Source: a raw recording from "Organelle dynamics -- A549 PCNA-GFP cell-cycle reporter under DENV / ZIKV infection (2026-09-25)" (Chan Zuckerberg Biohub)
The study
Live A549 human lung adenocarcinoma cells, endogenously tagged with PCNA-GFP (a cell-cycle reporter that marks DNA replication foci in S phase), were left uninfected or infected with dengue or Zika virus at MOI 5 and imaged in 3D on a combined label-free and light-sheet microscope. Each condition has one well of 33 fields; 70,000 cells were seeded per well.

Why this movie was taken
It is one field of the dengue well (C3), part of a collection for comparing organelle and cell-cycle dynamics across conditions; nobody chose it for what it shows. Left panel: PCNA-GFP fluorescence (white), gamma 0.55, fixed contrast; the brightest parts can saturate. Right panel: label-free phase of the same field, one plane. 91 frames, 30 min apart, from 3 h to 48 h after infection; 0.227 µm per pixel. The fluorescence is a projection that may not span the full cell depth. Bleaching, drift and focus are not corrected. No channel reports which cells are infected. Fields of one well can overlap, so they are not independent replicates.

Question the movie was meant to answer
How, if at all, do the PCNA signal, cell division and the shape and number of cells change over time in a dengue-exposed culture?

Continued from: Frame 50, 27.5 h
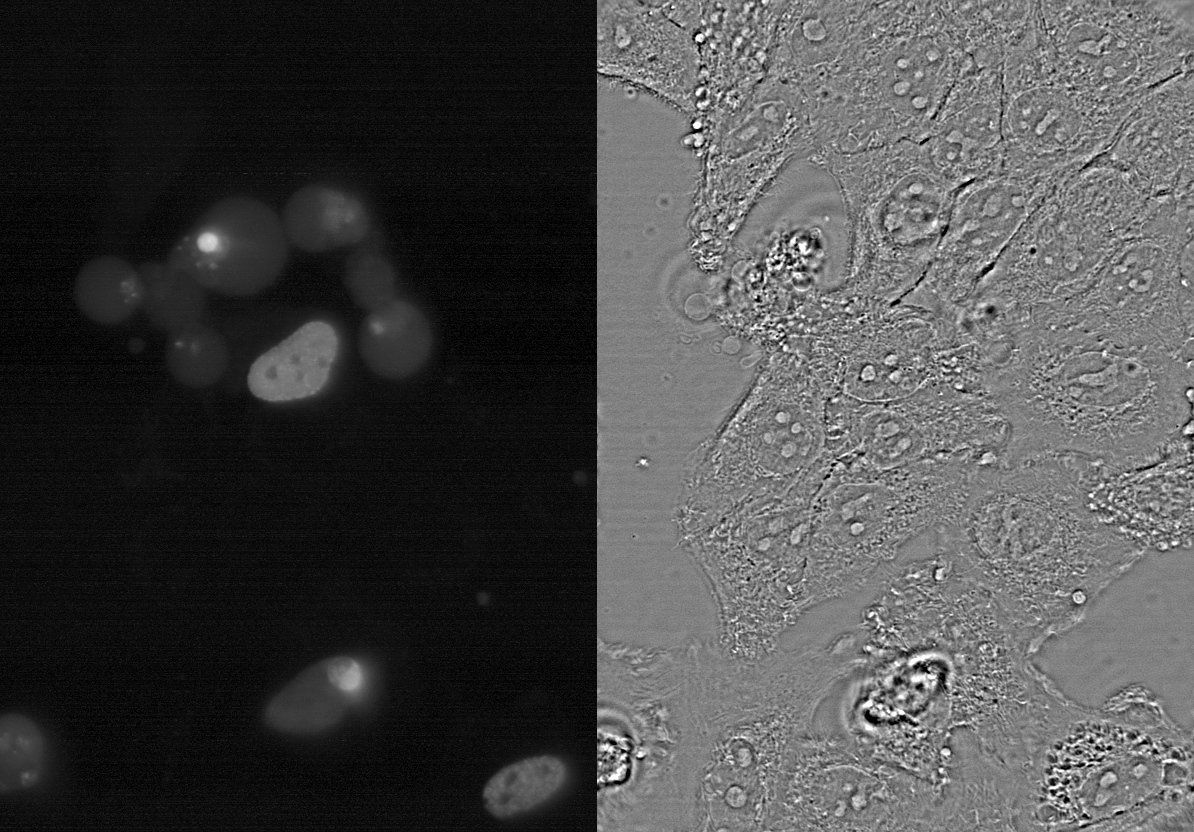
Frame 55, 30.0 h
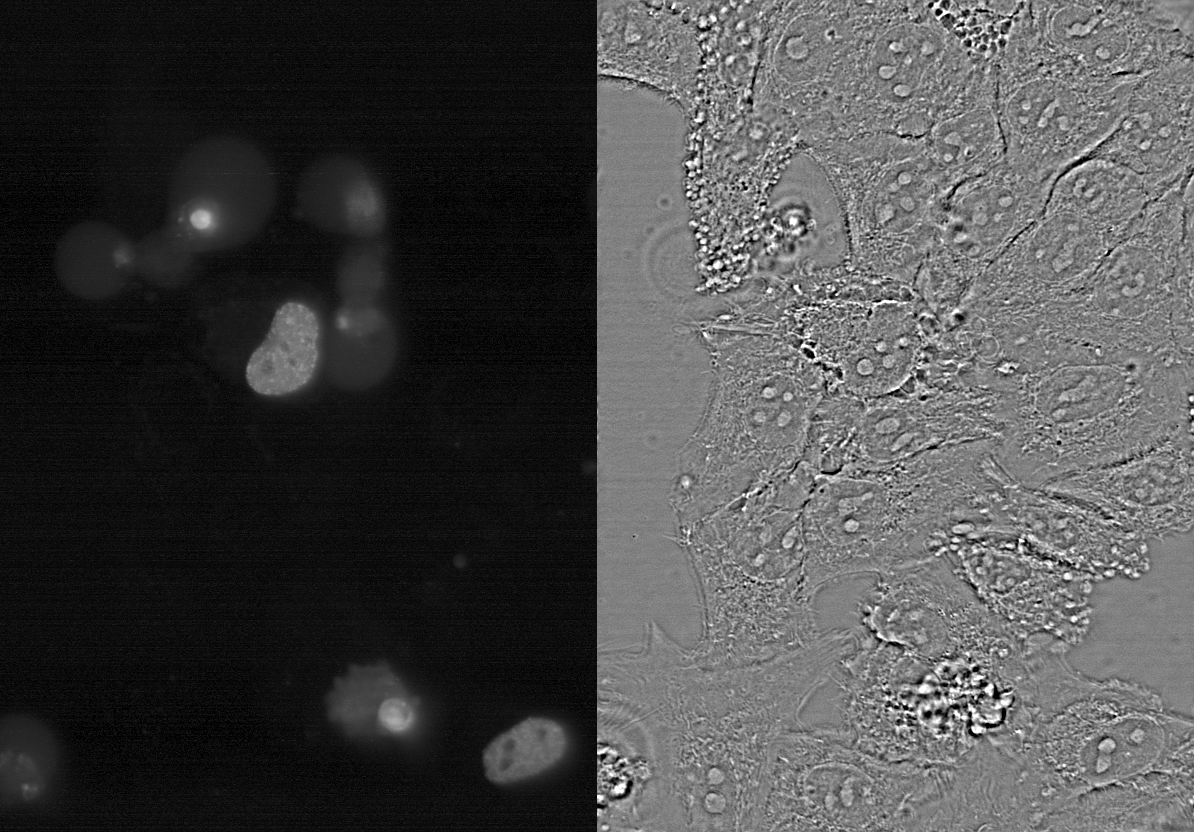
The middle cell has PCNA back on chromatin. A few foci reappear by 28 h, are dense by 29 h and remain scattered at 30 h. My call that it had finished S phase was therefore premature, or it entered G2 only briefly. Stalled replication restarting, DNA repair or re-replication could each reload the clamp, and PCNA alone cannot separate them. By 30 h the cell contracts again, with a vesicle-studded margin and a pinched but uncondensed nucleus.

A low-PCNA cell at the lower-right gap divides. Its nucleus becomes coarsely mottled at 28.5 h, a furrow pinches the rounded cell at 29 h, and two blebbing daughters respread by 29.5 h.

The lower-right PCNA-bright cell clears its vesicles by 28.5 h and respreads, so that stress was reversible. In contrast, a low-PCNA cell beside the left corpse narrows and becomes studded with vesicles or blebs, and a foamy cell appears at the upper edge.

One of the left corpse's swollen lobes fades away by 30 h, probably by rupture. The loose corpse turns from smooth to scalloped.

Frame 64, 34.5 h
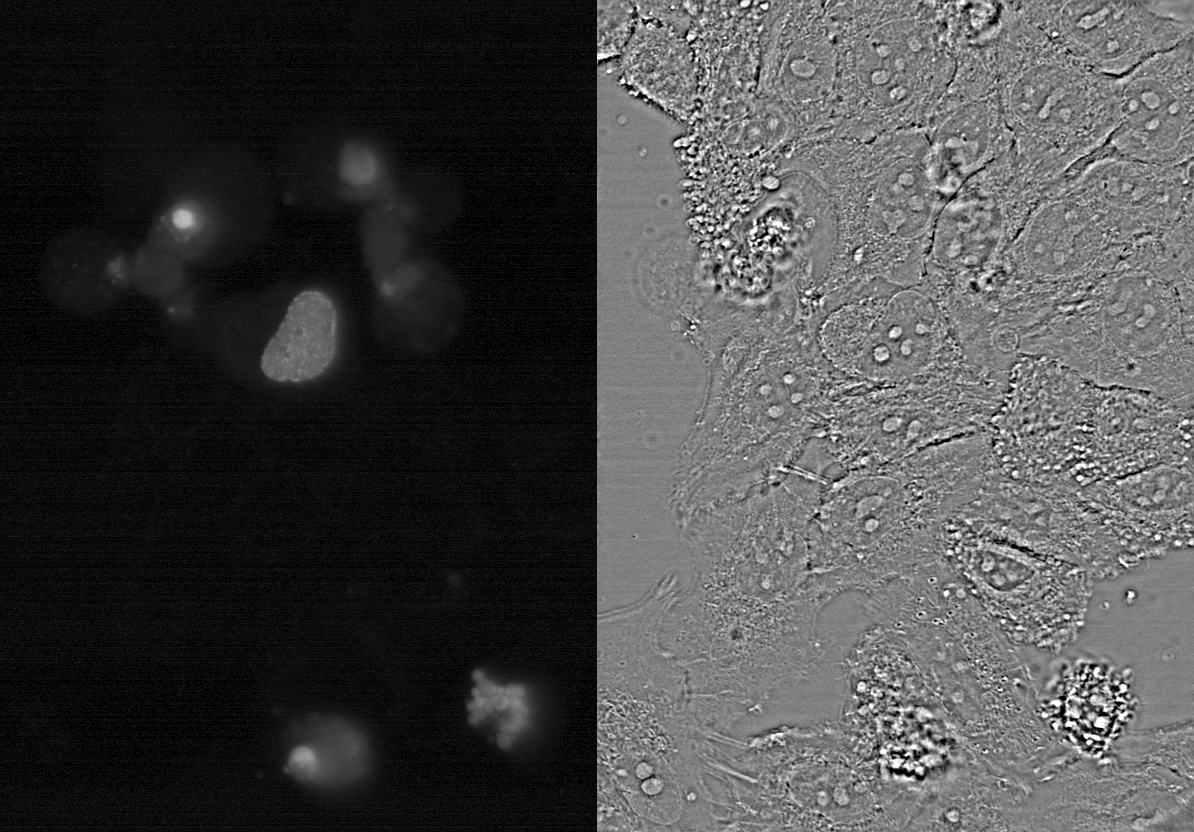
A fifth PCNA-bright cell dies: the lower-right one that entered S phase at 22 h. Its nucleus still looks intact through 30.5 h, but by 31 h its PCNA forms a compact, smooth body. Violent blebbing is clear at 31.5 h, and from 32 h PCNA lies in a persistent cluster of lobes, fitting apoptosis. Its recovery from vesiculation at 28.5 h was therefore only temporary. It still held replication foci at 30.5 h, so it died without finishing S phase.

The middle cell survives. Its PCNA foci become denser and brighter by 31 to 31.5 h, then weaken to finer dots, some at the rim. Renewed clamp loading is therefore sustained, but may reflect replication or repair. It stays contracted through 33 h, then respreads.

Low-PCNA cells go on dividing. At the right edge one large cell is rounded on retraction fibres at 32.5 h, becomes two apposed bodies at 33 h, and its daughters have flattened by 34 h. At the upper edge a cell cut by the field border is rounded at 33.5 h and flat again by 35 h, probably another division. The left corpse's large spheres fade further, probably from protein leakage, although its compact remnant stays bright.

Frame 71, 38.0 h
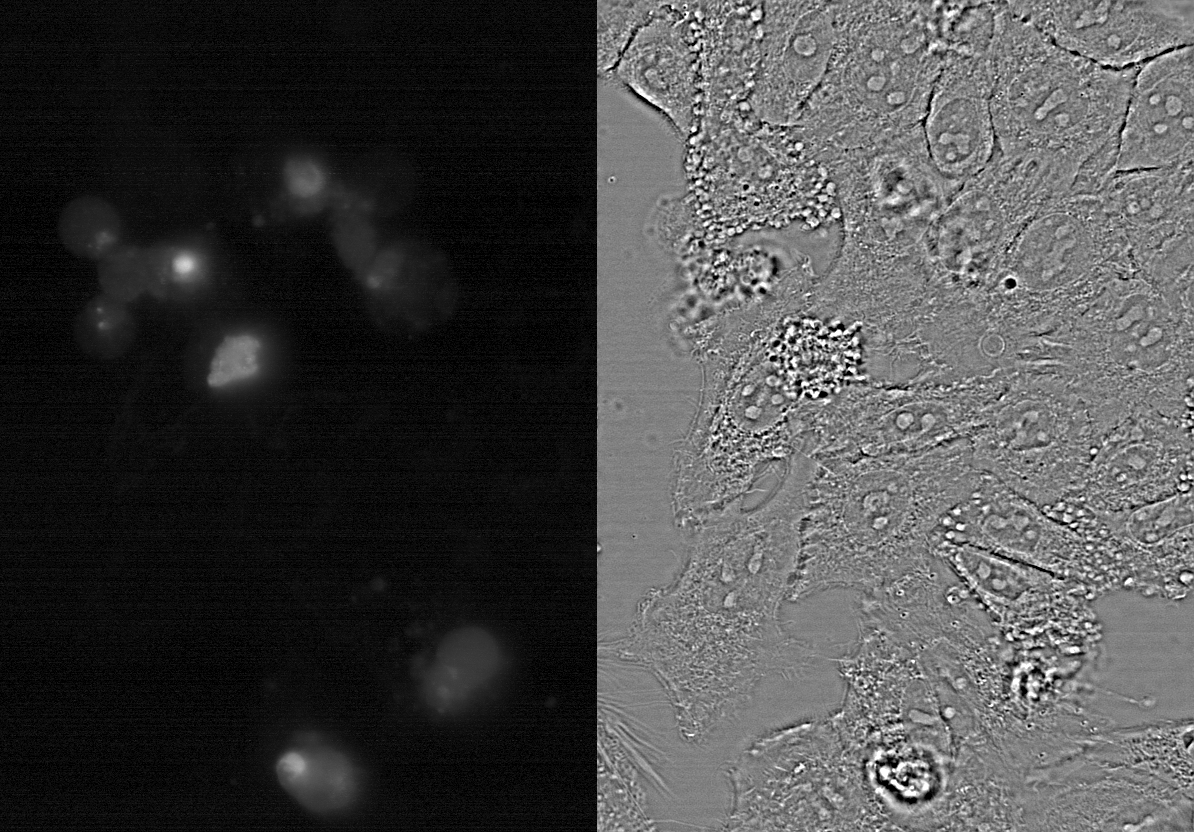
The middle cell, the last visibly PCNA-bright survivor, completes its second round of clamp loading and then dies. Its remaining PCNA foci dissolve by 35 h, leaving smooth PCNA around sharp nucleoli through 37.5 h, which fits clamp unloading and a G2-like state, whether the loading served replication or repair. The nucleus becomes angular at 37.5 h, and by 38 h it has shrunk to about half its area and the cell is rounded and violently blebbing. PCNA stays in the condensed, irregular nucleus rather than flooding the cell as it did at 8 h, so this is probably apoptosis, not mitosis. Every clearly PCNA-bright cell followed here has now died. Equally bright cells in three uninfected fields were still cycling at this time, so tag or light sensitivity alone is unlikely; dengue exposure, perhaps with these cells being more vulnerable, fits better. In other work dengue at the same dose left about 16% of A549 cells dead after 48 h [PMC3817122].

The lower-right corpse loses its lobed form by 37 h and swells into a dim, smooth PCNA-filled body, probably secondary necrosis. The vesicle-studded low-PCNA cell beside the left corpse broadens again, so it is still recovering. No division among the low-PCNA cells is clear in this interval.

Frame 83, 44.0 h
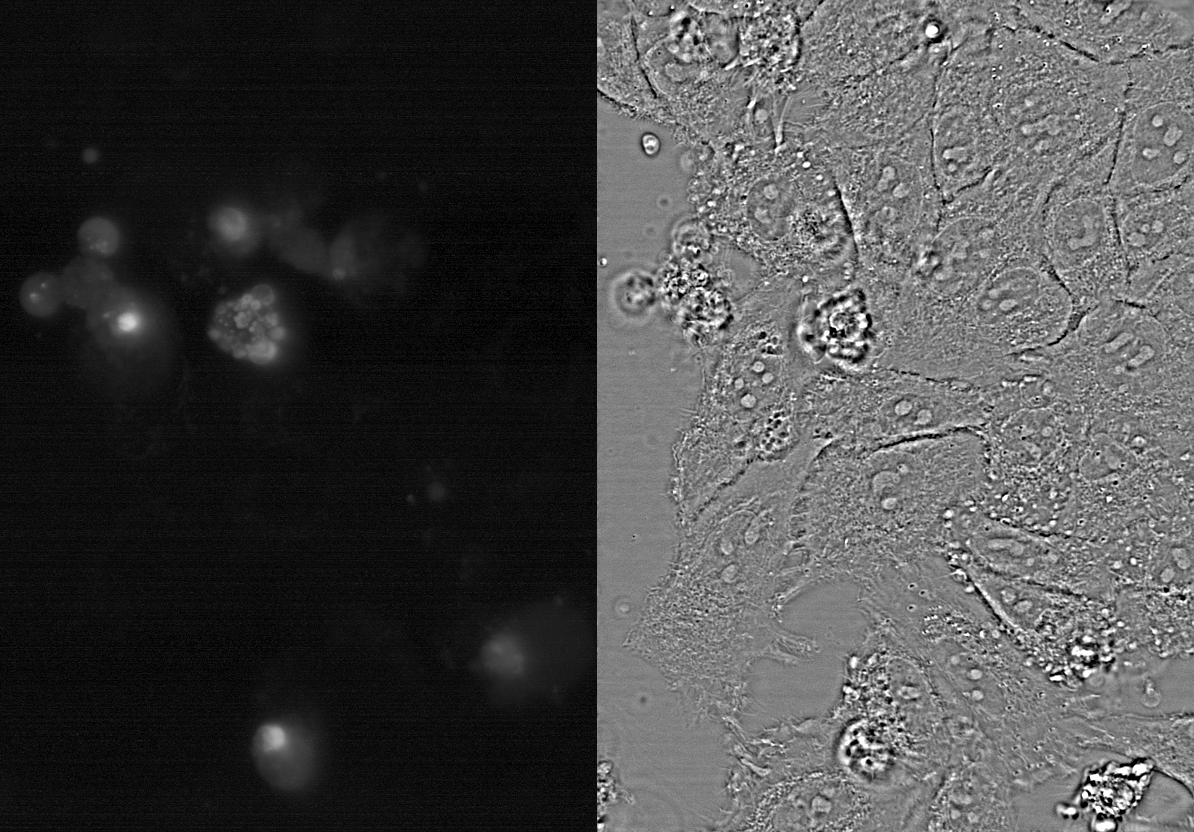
Death now clearly reaches cells without visible PCNA. A narrow upper cell, still spread with an intact nucleus at 38 h, collapses by 38.5 h into a round, blebbing cluster. At the lower right, cells that are flat with clear nuclei at 43 h are joined by a shrunken, refractile, blebbing cell by 43.5 h. Neither holds bright PCNA, so death is not confined to PCNA-bright cells, which weakens a purely tag-based explanation.

The middle cell's death is clearly apoptotic: its condensed nucleus and blebs break up into a packed cluster of PCNA-containing bodies, some with bright rims, by 41 to 42 h. The cluster persists at 44 h, so its membranes still retain protein and it has not yet swollen like the older corpses. The lower-right PCNA corpse is further along, fading to a small core inside a faint sphere, probably through leakage.

Low-PCNA cells still cover most of the substrate and divide. One at right is rounded at 39 h, two apposed cells at 39.5 h and flat by 40 h; another near the upper edge rounds at 43.5 h and is flat by 44 h, probably a division too. The cell below the new corpse fills with vacuoles at 42 to 43 h and largely clears by 44 h; debris uptake, stress or infection could cause this. The vesicle-studded upper cell respreads.

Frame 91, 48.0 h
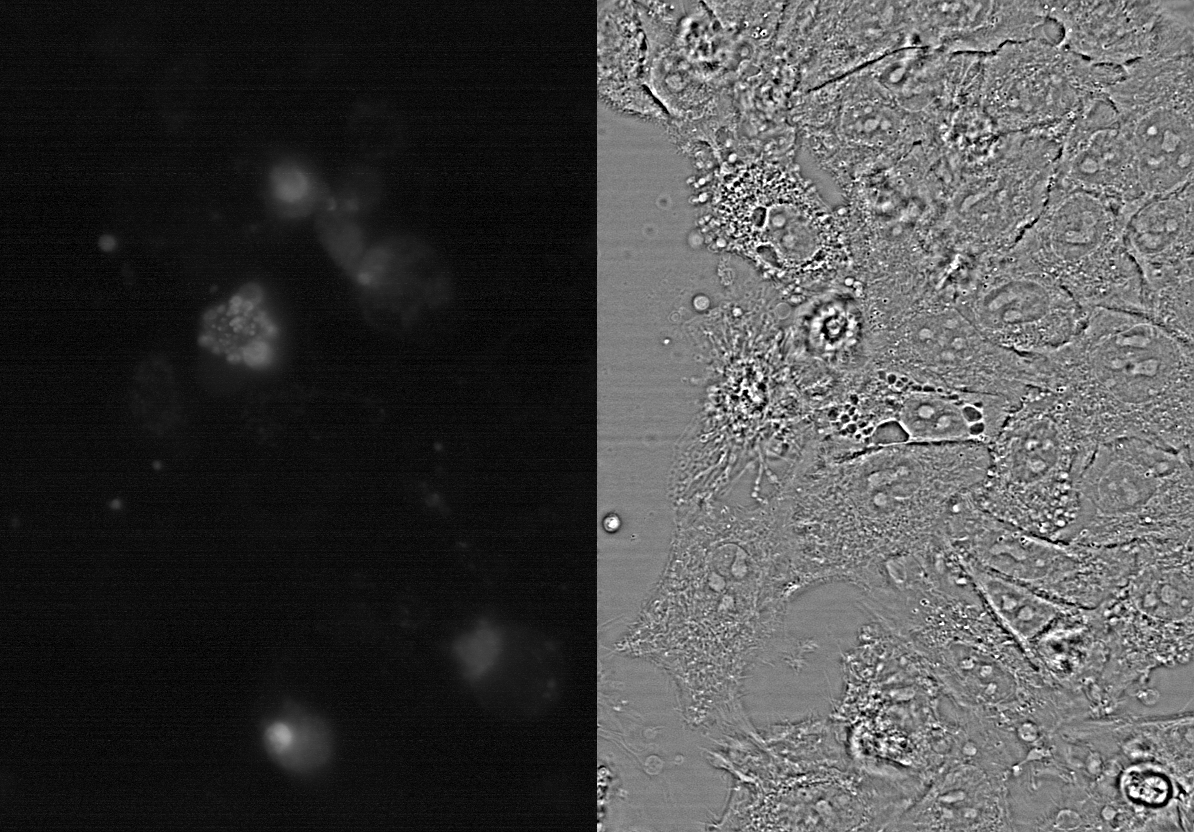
Low-PCNA cells near the open edge become increasingly stressed while others still divide. The cell below the central corpse, which had filled with vacuoles and cleared them, contracts by 45.5 h into a spiky, granular form on retraction fibres and stays so through 48 h, too long for an ordinary mitosis. Large clear vacuoles then crowd around intact nuclei in its neighbour and, later, in the upper edge cell. Swollen ER, macropinosomes or debris uptake could cause them; flavivirus infection is possible but unproven.

The lower-right refractile cell condenses into a compact body, so death has very probably claimed a cell without visible PCNA. Three other cells probably divide, though separated chromosome plates are not clearly seen. One upper-right cell is rounded at 45 h and replaced by two flat cells with re-forming nuclei at 45.5 h; its neighbour rounds at 45.5 h and has flattened by 46.5 h; at the upper-right edge a cell is round at 47 h, two apposed bodies at 47.5 h and flat by 48 h.

Loosely attached corpse fragments drift away by 46 h, while the central apoptotic cluster retains PCNA. Division thus persists alongside loss of the PCNA-bright cells. Uninfected fields kept theirs almost intact to 48 h, so the loss fits dengue exposure, but without an infection readout it cannot be assigned to virus in any one cell.

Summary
PCNA clamps polymerases to replicating DNA, so its nuclear pattern reports S phase; dengue replicates in the cytoplasm and could affect it only indirectly. The large upper cell finished S phase by 7 h, entered mitosis by 8 h, was probably in anaphase at 8.5 h and had two daughters by 9 h. Two smaller cells entered S phase together at 8.5 h; the right daughter followed at 15 h, about 6 h after its birth, while its sister stayed in G1. Death then came in a cluster. A lower-edge cell, both daughters and the lower-left cell collapsed between 18 and 20 h, blebbing with PCNA kept in shrunken nuclei, as in apoptosis. Several corpses later swelled and lost PCNA, probably through secondary necrosis. The lower-right cell, probably born at about 13 h and in S phase from 22 h, died at about 31 h still replicating. The middle cell replicated slowly, reloaded PCNA at 28 h, and died at 38 h. Low-PCNA neighbours kept dividing and filled much of the substrate, but some died from 38.5 h and others became vacuolated after 42 h.

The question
The movie answers the descriptive question well and the dengue question only by comparison. PCNA cycled normally at first (3 to 9 h), then every clearly PCNA-bright cell followed died (18 to 20, 31 and 38 h), leaving only corpse signal at 48 h. Division continued among low-PCNA cells, with chromosome plates at 13, 14, 15.5, 18.5 and 24.5 h, a furrow at 29 h, a pair of daughters at 33 h and probable divisions to 48 h. Cells became more crowded between 3 and 48 h, through division and perhaps immigration. Shape changed through mitotic rounding, reversible contraction, blebbing and, late, vacuolation. In three uninfected fields imaged the same way, PCNA-bright cells kept cycling and dividing, with one collapse, at 48 h. In two further fields of the dengue well, PCNA-bright cells also died: all in one field, several in the other, where at least three survived. Dengue exposure therefore fits the deaths better than tag or light alone, but each condition has a single well and no infection marker, so a well effect remains possible.

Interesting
1. Death fell first and mainly on PCNA-bright cells, although many neighbours showed almost no PCNA. Equally bright uninfected cells survived, so the tag and light are not enough; a clone more susceptible to dengue, or virus and tag stress combined, could explain it. The bias is clear here, its cause unknown, and low-PCNA cells died too after 38 h. Replicate wells, lower light doses and viral antigen staining at the end would test it.

2. The daughters born at 9 h died within about 30 min of each other, one in S phase and one in G1. They may have inherited damage, apoptotic proteins or infection from their mother. This is suggestive only: neighbours died at about the same time, and the possible sisters that entered S phase together died 18 h apart. Lineage tracking with caspase and viral reporters could compare sisters with unrelated pairs.

3. The middle cell kept PCNA foci for about 18 h, against 12 to 15.5 h in uninfected cells. Its foci halved in contrast between 18 and 19 h, as neighbours died, and never formed the usual bright late pattern. It lost nearly all of them by 27.5 h, then reloaded them from 28 to about 35 h. This could be stalled replication restarting, repair or re-replication. The slowing and reloading are clear in this one cell, their meaning is not. EdU pulses, γH2AX staining and DNA content could separate these.

